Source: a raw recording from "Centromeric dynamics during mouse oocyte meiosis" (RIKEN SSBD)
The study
Confocal time-lapses of mouse oocytes in meiosis, covering SUMO, PIAS ligases, Sgo2 and PP2A at centromeres, and centromeric cohesion.

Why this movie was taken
It is one of several recordings of oocytes expressing tagged SUMO1, SUMO2 or SUMO3 in the conjugatable (gg) form; this one is SUMO1, going by the folder name. Left panel: fluorescence, a maximum projection of 10 planes 2.7 µm apart, so depth is lost. Green is tagged SUMO1 ("NG" in the file name is probably the tag, mNeonGreen); magenta is not named, probably H2B-mCherry (chromosomes). Right panel: transmitted light, middle plane only. Field 30 µm, 0.085 µm per pixel. There are 64 frames about 10 min apart, 0 to 629.8 min, of which 28 are missing and black. The stage at the first frame is not recorded, and no treatment is mentioned. Images are smoothed, gamma 0.8, with one fixed contrast per channel for this movie, so a weak channel can show mostly background. Bleaching is uncorrected. Jumps of the whole field are probably microscope re-centring.
Question the movie was meant to answer (inferred): where is tagged SUMO1 in the oocyte relative to the chromosomes, and does its distribution change over time?

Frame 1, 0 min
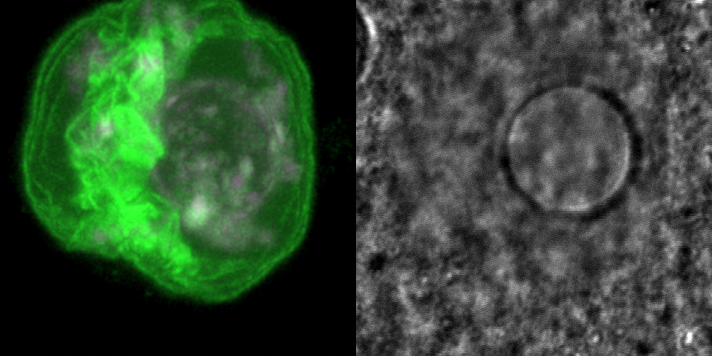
This is the nucleus (germinal vesicle) of a mouse oocyte in meiotic prophase I, before envelope breakdown. Oocytes hold here with low Cdk1 activity until released; Cdk1 then drives chromosome condensation, envelope breakdown and spindle assembly, followed by anaphase I and polar body extrusion. SUMO ligases such as PIAS proteins attach SUMO1 to target proteins and proteases remove it, so its location reports mainly where conjugates gather, plus a free pool. The movie asks where that is, relative to chromosomes, as meiosis proceeds.

The nucleus is still intact: SUMO1 outlines a compartment about 25 µm across and is far weaker in the cytoplasm. In other cells SUMO1 modifies RanGAP1 at nuclear pores (PMC12246119), which probably explains the rim. The envelope is wavy and, on one side, SUMO1 forms a dense mass of sheets and creases, most simply read as folded envelope seen through the projection. Such folding may precede breakdown, but one frame cannot show that.

The smooth sphere in transmitted light, about 11 µm wide, is the nucleolus. Faint, probable chromatin signal rings and patches its surface, suggesting the surrounded-nucleolus arrangement of mature oocytes. SUMO1 is also raised over several of these chromatin clumps, most strongly over one beside the nucleolus, perhaps pericentromeric heterochromatin; no individual condensed chromosomes are resolved.

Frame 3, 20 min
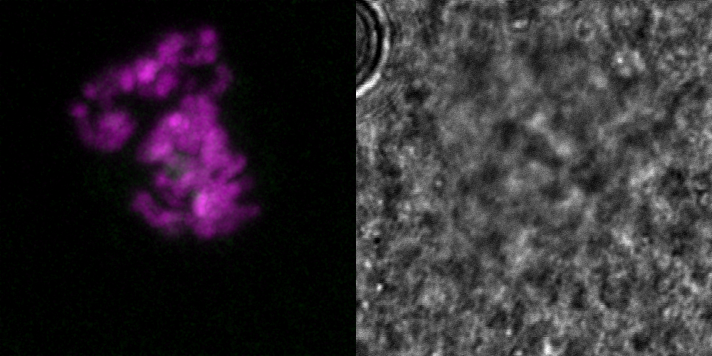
The oocyte has left prophase arrest: germinal vesicle breakdown occurred within these 20 min, presumably driven by rising Cdk1 activity. The SUMO1-marked envelope and its folded mass are gone, and the nucleolus no longer shows in transmitted light. Their order is unresolved, but the earlier folding now looks like a probable prelude to breakdown.

The chromatin has condensed into bright, lumpy, partly separate bodies in an irregular cluster about 18 µm long, which strengthens the reading of the second marker as chromatin. No spindle-like alignment is evident, fitting early prometaphase I.

Most SUMO1 has left, but what remains is concentrated on the chromatin. Mixing of the nuclear pool into a far larger cytoplasm could explain the overall drop; dispersal of pore-bound conjugates and SUMO protease activity may contribute. Over the chromosomes SUMO1 stays several times above the cytoplasm, covers most of the cluster and is strongest in a few patches, one coinciding with a bright chromatin clump and another in a central gap. This is probably conjugate retained on chromatin or nuclear-body material while the soluble pool disperses. The patches are too broad and uneven to be one centromeric spot per chromosome.

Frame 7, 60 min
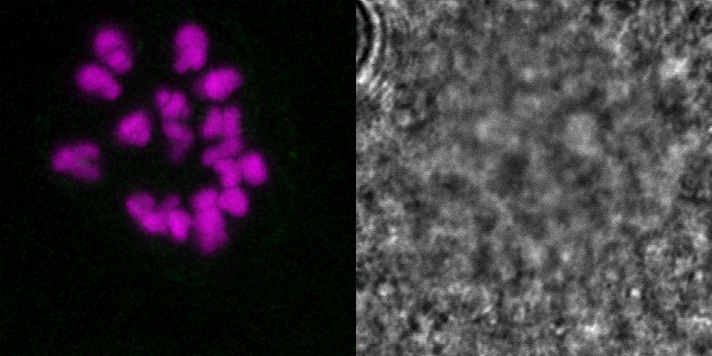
The oocyte is advancing through prometaphase I: its chromosomes finish condensing, separate from one another and spread outward. The tangled cluster has resolved into compact bodies about 2-3 µm long, several with two lobes, as expected for bivalents (homologue pairs joined by crossovers). Fewer than the expected 20 can be counted, since some overlap in projection. Condensin probably drives the compaction.

Most bivalents now lie around a largely empty centre, in an array about 18-19 µm across. In other mouse oocytes, a ball of microtubules forms after breakdown and pushes chromosomes to its surface, so this is probably an early spindle; no spindle marker confirms it. They show no metaphase alignment.

The SUMO1 that covered the chromatin at 20 min has been lost by 40 min, through deconjugation or dissociation. At 40 min one round SUMO1 body about 2 µm wide touches an outlying forked bivalent; by 60 min it has shrunk to a faint spot there, probably a nuclear-body or nucleolar remnant dissolving. SUMO1 also faintly outlines a territory about 22 µm across around the chromosomes, close to the former nucleus in size, with a dim haze inside. This could be envelope or pore remnants enclosing the forming spindle. No repeated centromeric SUMO1 spots are detectable.

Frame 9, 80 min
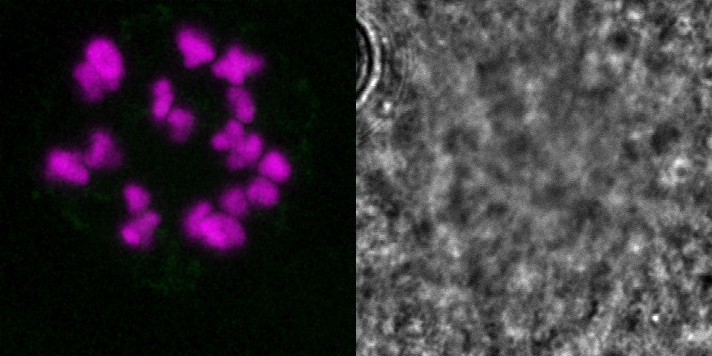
The oocyte remains in prometaphase I, and its bivalents are still moving outward and apart. The chromosome array has widened from about 18 to nearly 21 µm in one direction, with little change in the other, and its clear centre is larger. Neighbours separate at different moments: one inner bivalent moved out beside the outlying one, and crowded groups loosened. This fits an expanding microtubule ball pushing chromosomes outward, probably helped by motors on the chromosome arms, though the spindle itself is unlabelled. The bivalents left inside the ring may lie on the ball's upper or lower surface, flattened into view by projection. No metaphase plate is forming.

SUMO1 now forms faint, patchy arcs just outside the chromosomes, slightly clearer than at 60 min. They could be conjugates on envelope-derived membrane or pore remnants around the spindle region, or a local soluble pool, but the signal is close to background. The possible trace within the outlying bivalent is gone, and centromeric SUMO1 remains undetectable.

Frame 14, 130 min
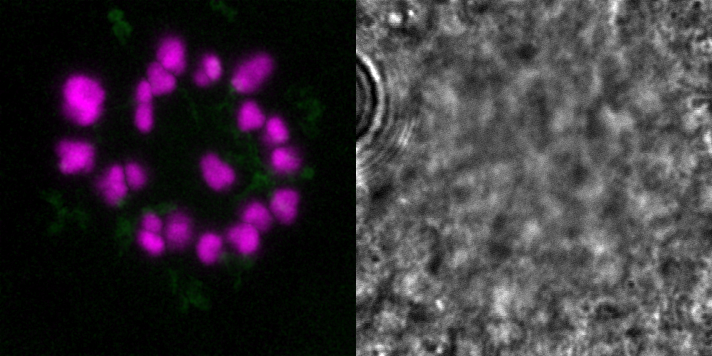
The oocyte is still in prometaphase I, but its bivalents are now separating along the ring more than moving outward. The array has stayed about 20-21 µm wide while crowded groups opened up and about 19 bodies became countable, near the expected 20. Only one bivalent now lies well inside. A spherical shell seen in projection should show several there, so this favours a belt around the spindle viewed roughly along its axis. In other mouse oocytes, chromosomes form such a prometaphase belt before the spindle elongates; without a spindle marker, this remains probable.

SUMO1 has gathered into clearer clumps outside the ring, with faint strands inside it. Their discrete shape favours conjugates on a structure, possibly envelope or pore remnants, over a freely soluble pool. SUMO1 also overlaps one lobe of one bivalent and the edges of a few others. These could be early chromosomal or centromeric accumulation, but projection overlap is possible, and most bivalents show none.

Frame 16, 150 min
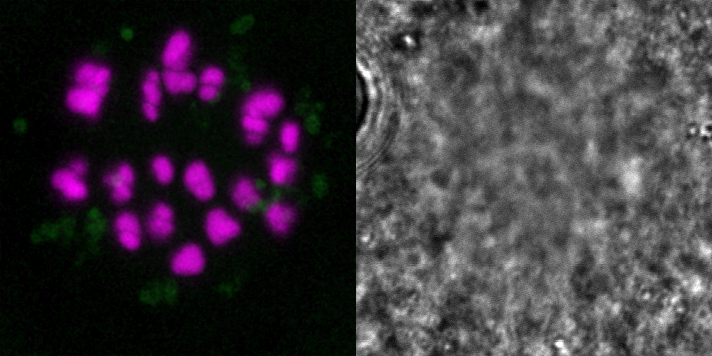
The oocyte remains in prometaphase I, and its bivalents are rearranging rather than spreading. The belt held its outline until about 140 min, then broke open on one side: several bivalents moved inward, joining the central one and filling about half of the clear middle. The array is still about 21 µm across. A tilting belt should look narrower, so tilt alone fits poorly; bivalents are more likely moving individually over or into the unlabelled spindle, perhaps as kinetochores begin engaging microtubules. Several now show clearer lobes and roughly parallel long axes, possibly early stretching or orientation by spindle forces, but there is no metaphase plate.

SUMO1 persists outside the chromosomes as more compact, rounded clumps, while the strands inside have largely faded, suggesting that its carriers, perhaps membrane or pore remnants, are being gathered or excluded from the spindle region. The SUMO1 overlap on one bivalent lobe at 130 min did not last, and a different bivalent now shows overlap, which favours chance projection over centromeric accumulation.

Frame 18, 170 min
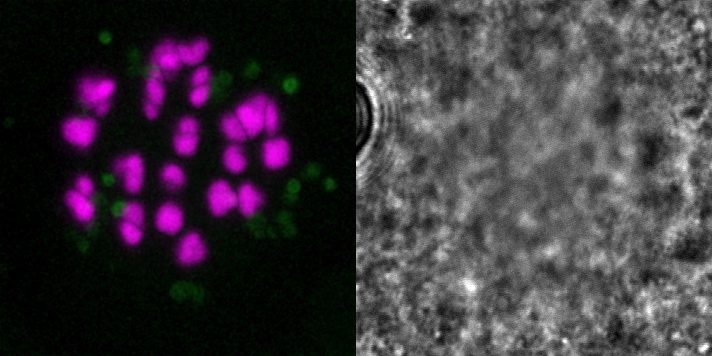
The oocyte is still in prometaphase I, and its bivalents have continued to redistribute inward. The array has tightened from about 21 to 19 µm, and the belt's clear middle is now largely occupied, with a two-lobed bivalent in the formerly empty half. About 20 bodies are countable. Many two-lobed bivalents share a roughly common long-axis direction, more clearly than before. This is consistent with kinetochores engaging an increasingly bipolar spindle that begins to orient homologues, but the spindle and centromeres are unlabelled, and no metaphase plate has formed.

SUMO1 has shifted from diffuse clumps toward brighter, rounded bodies about 1 µm wide, some with a paler centre. Their shape suggests conjugates on the surface of vesicle-like remnants or in the shell of a protein body. Most lie outside the chromosomes, but two now sit between bivalents near the array's edge, weakening strict exclusion, unless they lie above or below it. One overlaps a bivalent's edge; there is still no repeated centromeric pattern.

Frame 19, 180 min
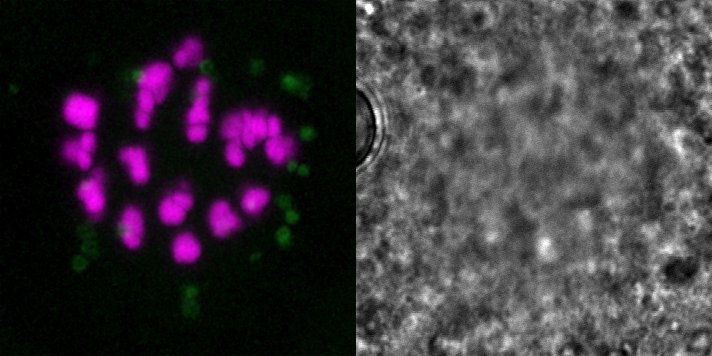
The oocyte remains in prometaphase I, and its bivalents are still shifting individually. The array stays about 19 µm across, but the centre has partly reopened: one two-lobed bivalent now lies end to end with an outer neighbour, while another appears to have joined the group on the opposite side. The inward redistribution at 170 min was therefore not a steady move toward a plate. Such back-and-forth movement fits unstable kinetochore-microtubule attachments or chromosomes sliding over the spindle surface, although neither is labelled. Many bivalents keep a similar long-axis direction, so their orientation seems more persistent than their position.

SUMO1 remains in rounded, often pale-centred bodies, now mostly strung along the array's outer edge. The two bodies between bivalents have probably moved about 2 µm, since two similar bodies now overlap neighbouring bivalents on the same side. The bodies can therefore come alongside chromosomes, or pass above or below them, so exclusion from the array is not strict. Each overlap is a rounded body of the same kind, at varying positions and not on most bivalents, so projection or contact remains likelier than centromeric recruitment.

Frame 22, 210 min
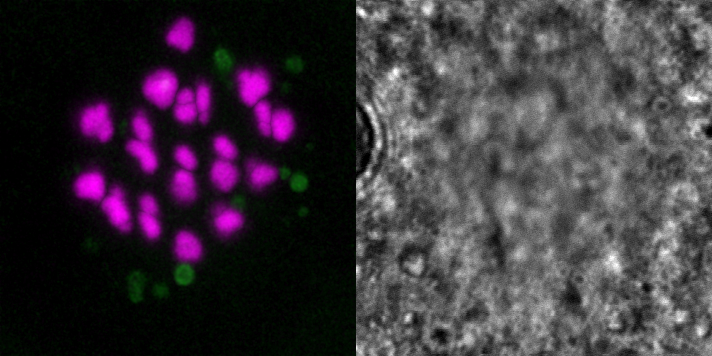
The oocyte remains in prometaphase I, but its bivalents now fill the former clear centre in a more evenly spaced array. Crowded groups have opened, and several two-lobed bodies, about 4-5 µm long, lie near-parallel in the middle. Narrow gaps between their lobes suggest homologues pulled toward opposite poles while still joined, although some could be two bivalents end to end. This strengthens the case for kinetochores engaging a spindle that is becoming bipolar. The smoother, less granular middle in transmitted light fits an organelle-poor spindle region. One bivalent sits well outside the rest, and there is no metaphase plate.

SUMO1 bodies are fewer: about 14 are detectable, faint ones included, against about 17 at 180 min and 20 at 170 min. The clusters have thinned, and the largest separate bodies now reach about 2 µm, with at least one clear shell. Coalescence is probable, but was not seen directly, and some bodies may have left the imaged depth. Most remain peripheral. Several earlier bivalent overlaps have disappeared, leaving a possible one on a large bivalent and no repeated centromeric pattern.

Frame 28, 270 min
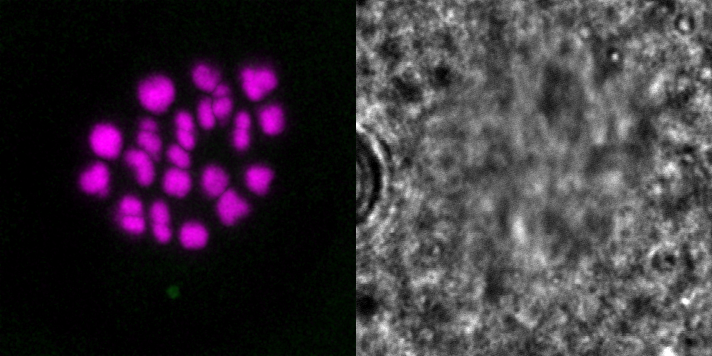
The oocyte is still in meiosis I, with its bivalents paired and its array tightening. The outlying bivalent has rejoined the others, and the array has shrunk from about 18 to 16-17 µm, consistent with kinetochore attachments and spindle forces gathering the chromosomes. At least one long body at 210 min was two bivalents end to end, since its parts separated by 220 min, so its length was not evidence of stretching. Rounded bodies now sit beside two-lobed ones, probably bivalents viewed at different angles. No edge-on plate is visible, but a plate viewed face-on could also look like this spread disc.

SUMO1 bodies were still numerous at 220 min, one shell overlapping a bivalent. By 270 min only one remains, about 3 µm from the nearest chromosome. Bleaching alone fits such a selective loss poorly; dispersal, deconjugation or movement out of the imaged volume are possible. What is left is a faint, even SUMO1 haze filling the chromosome region, inside a darker ring of cytoplasm. SUMO1 is known on spindles in mitotic and meiotic cells (PMC4616058), so the haze may be spindle-bound, or a free pool in a space cleared of organelles. It is not stronger on the chromosomes than between them, so transfer to centromeres is unsupported.

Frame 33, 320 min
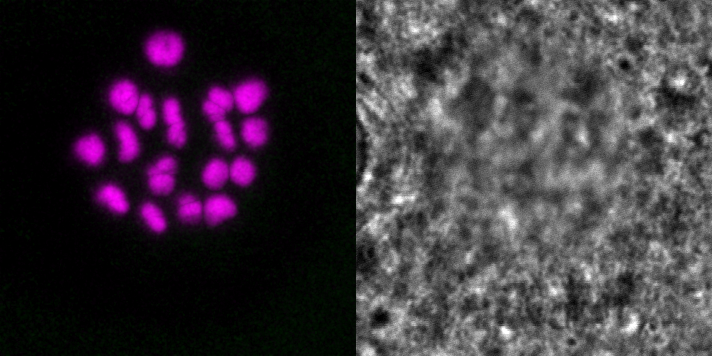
The oocyte is still in meiosis I, with no sign of homologue separation, and its bivalents are gathering while one stands apart. Without that outlier the array spans about 13 by 16-17 µm, shorter along the direction most elongated bivalents share; this alone could be early congression toward a spindle equator. But the faint SUMO1 haze around the bivalents forms a nearly round zone, 15-16 µm across in every direction, inside a darker ring of cytoplasm. If the haze marks the unlabelled spindle region, the spindle axis is not lying clearly in the image plane, which weakens that reading and favours a view roughly along the axis.

The large round outlier is separated from its nearest neighbour by about 2 µm of clear space. It may not yet be stably attached; a large round bivalent inside the array at 270 min is a possible source. The mixture of round and elongated bivalents argues against a finished plate viewed face-on.

The last SUMO1 body is gone from view. No chromosomal or centromeric SUMO1 replaces it: the haze is no stronger on the bivalents than between them, though weak pools could lie below this contrast.

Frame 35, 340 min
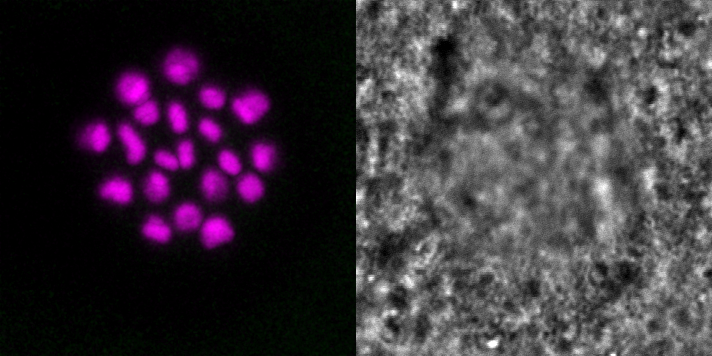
The oocyte is still in meiosis I, and its bivalents are now spreading into an evenly spaced, nearly circular array. Twenty separate bodies can be counted, matching the mouse's 20 bivalents and giving no sign of homologue separation. Two long bodies each resolved into two bivalents, so their apparent stretching was again end-to-end neighbours.

Without the former outlier, the array has lengthened again from about 13 to 15 µm, and the outlier has drawn closer to its neighbours, so the shortening at 320 min was not lasting congression. With it, the disc is about 17 µm across both ways, larger bivalents lie mostly outside and smaller ones inside, and fewer clefts show. The diffuse SUMO1 zone is likewise round, about 15 µm across and centred on the disc, with a dark ring around it. Both fit a spindle viewed roughly end-on, with bivalents forming a plate and turning their long axes toward the viewer as homologues bi-orient, but lost depth and an unlabelled spindle leave it unproven.

SUMO1 is not stronger on the chromosomes than between them, and no centromeric spots are detectable at this contrast.

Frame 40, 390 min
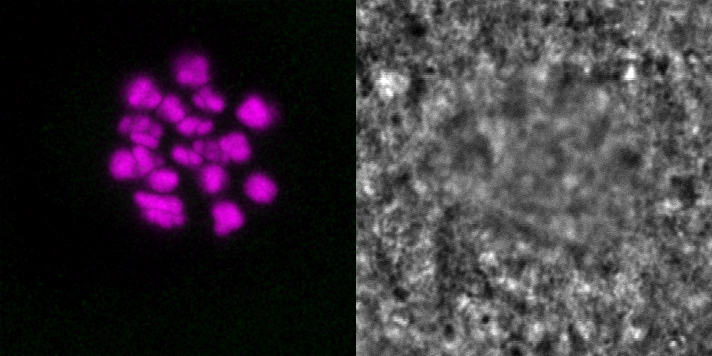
The oocyte held a stable arrangement of paired homologues until 360 min, and by 390 min its spindle has probably begun to tilt. Until 360 min its 20 bivalents stayed separate in a disc about 17 µm across, with most large bivalents outside and small ones inside, and the diffuse SUMO1 zone stayed round, about 15 µm wide. That persistence strengthens the reading of a metaphase-like plate viewed roughly end-on.

Now the array has contracted to about 14 by 16 µm, and many bodies overlap or show sharp clefts, some dividing them into three or more lobes. At the same time the SUMO1 zone has become oval, about 18 by 13-14 µm, and reaches beyond the chromosomes. If it marks the spindle region, its change from round to oval is what a spindle turning out of the end-on view would give, and bivalents turning toward their side profiles would then overlap. Homologue separation along the viewing axis could also crowd the projection, but two separated sets are not resolved, so there is no evidence for anaphase.

SUMO1 is not enriched on the chromosomes, so these changes come without a visible gain there.

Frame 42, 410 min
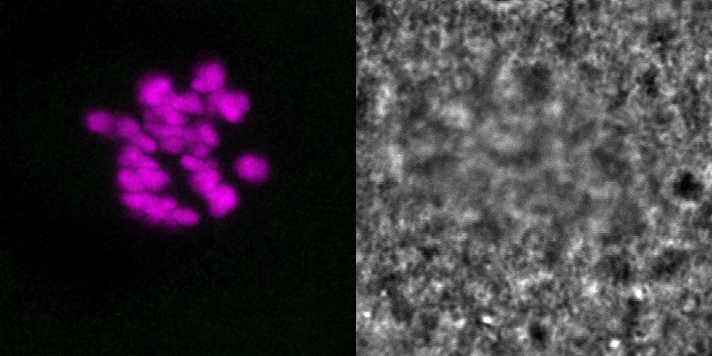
The oocyte's spindle is probably tilting further, so its paired homologues now point along one common direction and their disc is losing its even spacing. Between 390 and 400 min crowding increased only moderately. By 410 min most bodies had merged into overlapping chains, several about 6-7 µm long and roughly parallel, with one lobe protruding beyond the disc's former edge and one compact body standing apart on the opposite side.

The diffuse SUMO1 zone has lengthened to about 18-20 µm while narrowing to about 12-13 µm, and it now extends several micrometres past the chromosomes on one side, roughly along the direction the chains share. If it marks the spindle region, this is a spindle turning out of its end-on view, which brings bivalents into side profile and superimposes them. Early anaphase along a partly tilted axis could also lengthen the bodies, especially the protruding one, but some chains include neighbours end to end. Homologue separation is usually well advanced within 20 min, yet two sets are still not resolved.

SUMO1 is still not enriched on the chromosomes.

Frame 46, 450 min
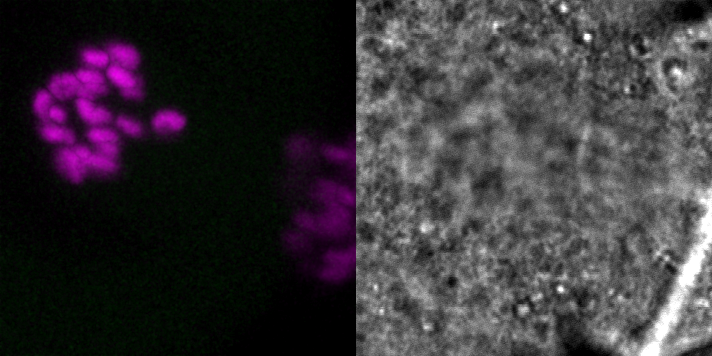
The oocyte has completed homologue separation: anaphase I began and moved far between 430 and 450 min, when separase presumably cleaved arm cohesin. At 430 min the disc had reopened into about 15 or more bodies with no second set. By 450 min two groups lie roughly 20 µm apart, and the bodies in the complete group are smaller, as expected for single homologues. Their separation runs roughly along the direction the long bodies shared at 410-430 min, which supports a tilting spindle turning bivalents toward side view.

The second group, dimmer and partly out of view, lies near the oocyte edge and is probably destined for the first polar body; greater depth may explain its dimness. One chromosome trails behind the retained group on the side facing the other, probably a laggard. Polar body closure is not resolved. SUMO1 forms no discrete structure on either group or between them; its diffuse signal between the groups is no brighter than the rest of the cytoplasm.

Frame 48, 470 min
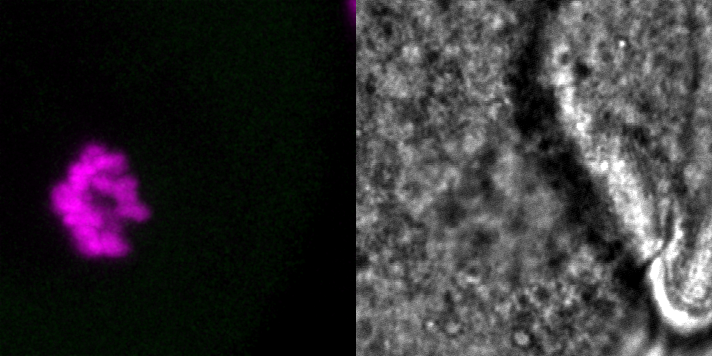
The oocyte is pinching off its first polar body while the homologues it kept gather into a compact telophase I ring. A boundary absent at 450 min appears in transmitted light at 460 min between those chromosomes and a lobe at the oocyte edge, and by 470 min it is a longer, sharper division. Actomyosin, guided by the central spindle, probably drives this furrow, although neither is labelled. A sliver of the second chromosome group lies on the lobe's side, supporting its polar body fate; complete closure is not shown.

The probable laggard drew in by 460 min and is only a projection on the ring by 470 min, so its delay was apparently corrected. The retained group shrank from about 12 to 10 µm long, and its separate bodies merged around a clear centre. Spindle-pole clustering and telophase compaction could explain this; no nuclear rim of SUMO1 appears. SUMO1 remains undetectable on the chromosomes or at the division site.

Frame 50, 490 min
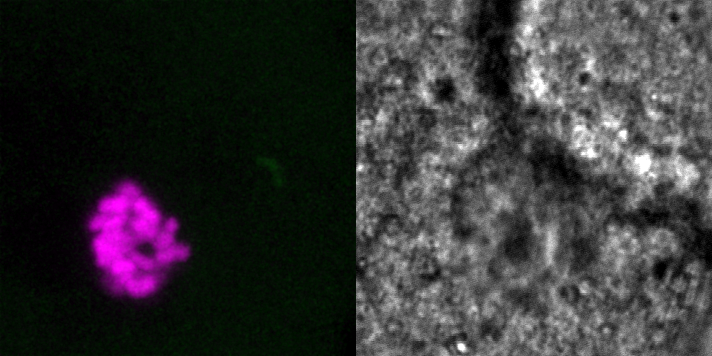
The oocyte is probably finishing first polar body formation: a short, curved SUMO1 structure, about 3 µm long and absent at 470 min, has appeared at or near the boundary between the lobe and the retained chromosomes. It lies roughly 9 µm from those chromosomes, so this is not centromeric recruitment. Its position suggests SUMO1 conjugates on the central spindle or a forming midbody, the bundled microtubules left as the furrow tightens. In mitotic and meiotic cells, SUMO1 has been reported on the spindle (PMC4616058). A membrane-associated patch or aggregate is also possible, since neither structure is labelled, and closure remains unproven.

Diffuse SUMO1 in the oocyte cytoplasm is also brighter than at 470 min, opposite to bleaching. New reporter synthesis, release from conjugates or a change of depth could cause this.

The retained homologues stay condensed in a ring about 10 µm long. Its central gap is smaller and more enclosed, while separate lobes project from the side facing the polar body, so compaction has not clearly continued. No SUMO1 nuclear rim has formed, consistent with the known passage of oocytes into meiosis II without rebuilding a nucleus.

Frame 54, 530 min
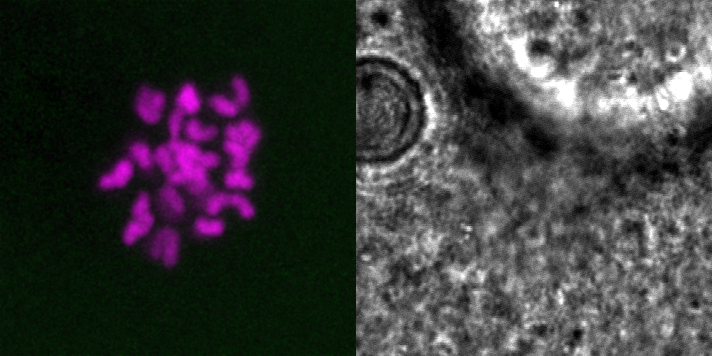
The oocyte has moved straight into a prometaphase II-like state: its retained chromosomes have broken out of the telophase ring and scattered, still condensed. At 500 min they were still in a ring about 10 µm long, with clearer lobes and a wider gap. By 530 min they span about 13 by 16 µm, with gaps between them that a simple change of viewing angle would not create. Rebounding Cdk1 activity and a reorganising spindle probably drive this dispersal, though neither is labelled.

About 15 bodies are separable around a crowded centre, and several are bent or two-lobed. These fit dyads, sister chromatids joined at centromeres by cohesin that Sgo2-PP2A is known to protect through meiosis I; the count gives no sign of wholesale sister separation.

The polar body boundary persists, but the SUMO1 structure beside it was already out of view at 500 min; it may have left the imaged depth or dispersed. Diffuse SUMO1 in the cytoplasm has meanwhile about doubled since 470 min in displayed brightness, evenly over chromosomes and cytoplasm. That fits a growing free pool, perhaps from continued synthesis of the reporter, better than recruitment to any structure. SUMO1 forms neither a nuclear rim nor detectable centromeric spots.

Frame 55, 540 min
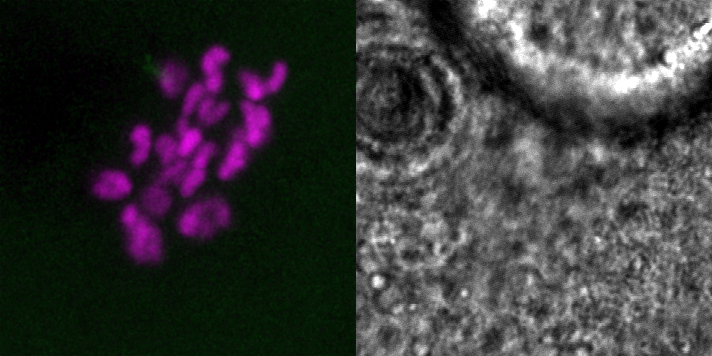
The oocyte is still in a prometaphase II-like state, and its condensed chromosomes are spreading farther along one axis. The array has lengthened from about 17 to 20 µm but remains roughly 12 µm across, and its crowded centre has opened into separate bodies. Several elongated chromosomes now lie near-parallel to that axis. Spindle forces probably drive this as meiosis II microtubules reorganise, although a turning array could add to the lengthening; no plate has formed. The broad bodies at one end could be dyads with splayed chromatids or overlapping neighbours.

A faint, fibrous SUMO1 structure about 3 µm long has reappeared, projected onto the polar body boundary and beside one dim, outlying chromosome. Recurrence near the boundary fits a persistent structure moving through the imaged depth, such as a midbody remnant, though a new conjugate patch is equally possible. Only one chromosome lies beside it, so centromeric recruitment remains unsupported. The boundary itself now looks smoother and more continuous, consistent with a rounding polar body.

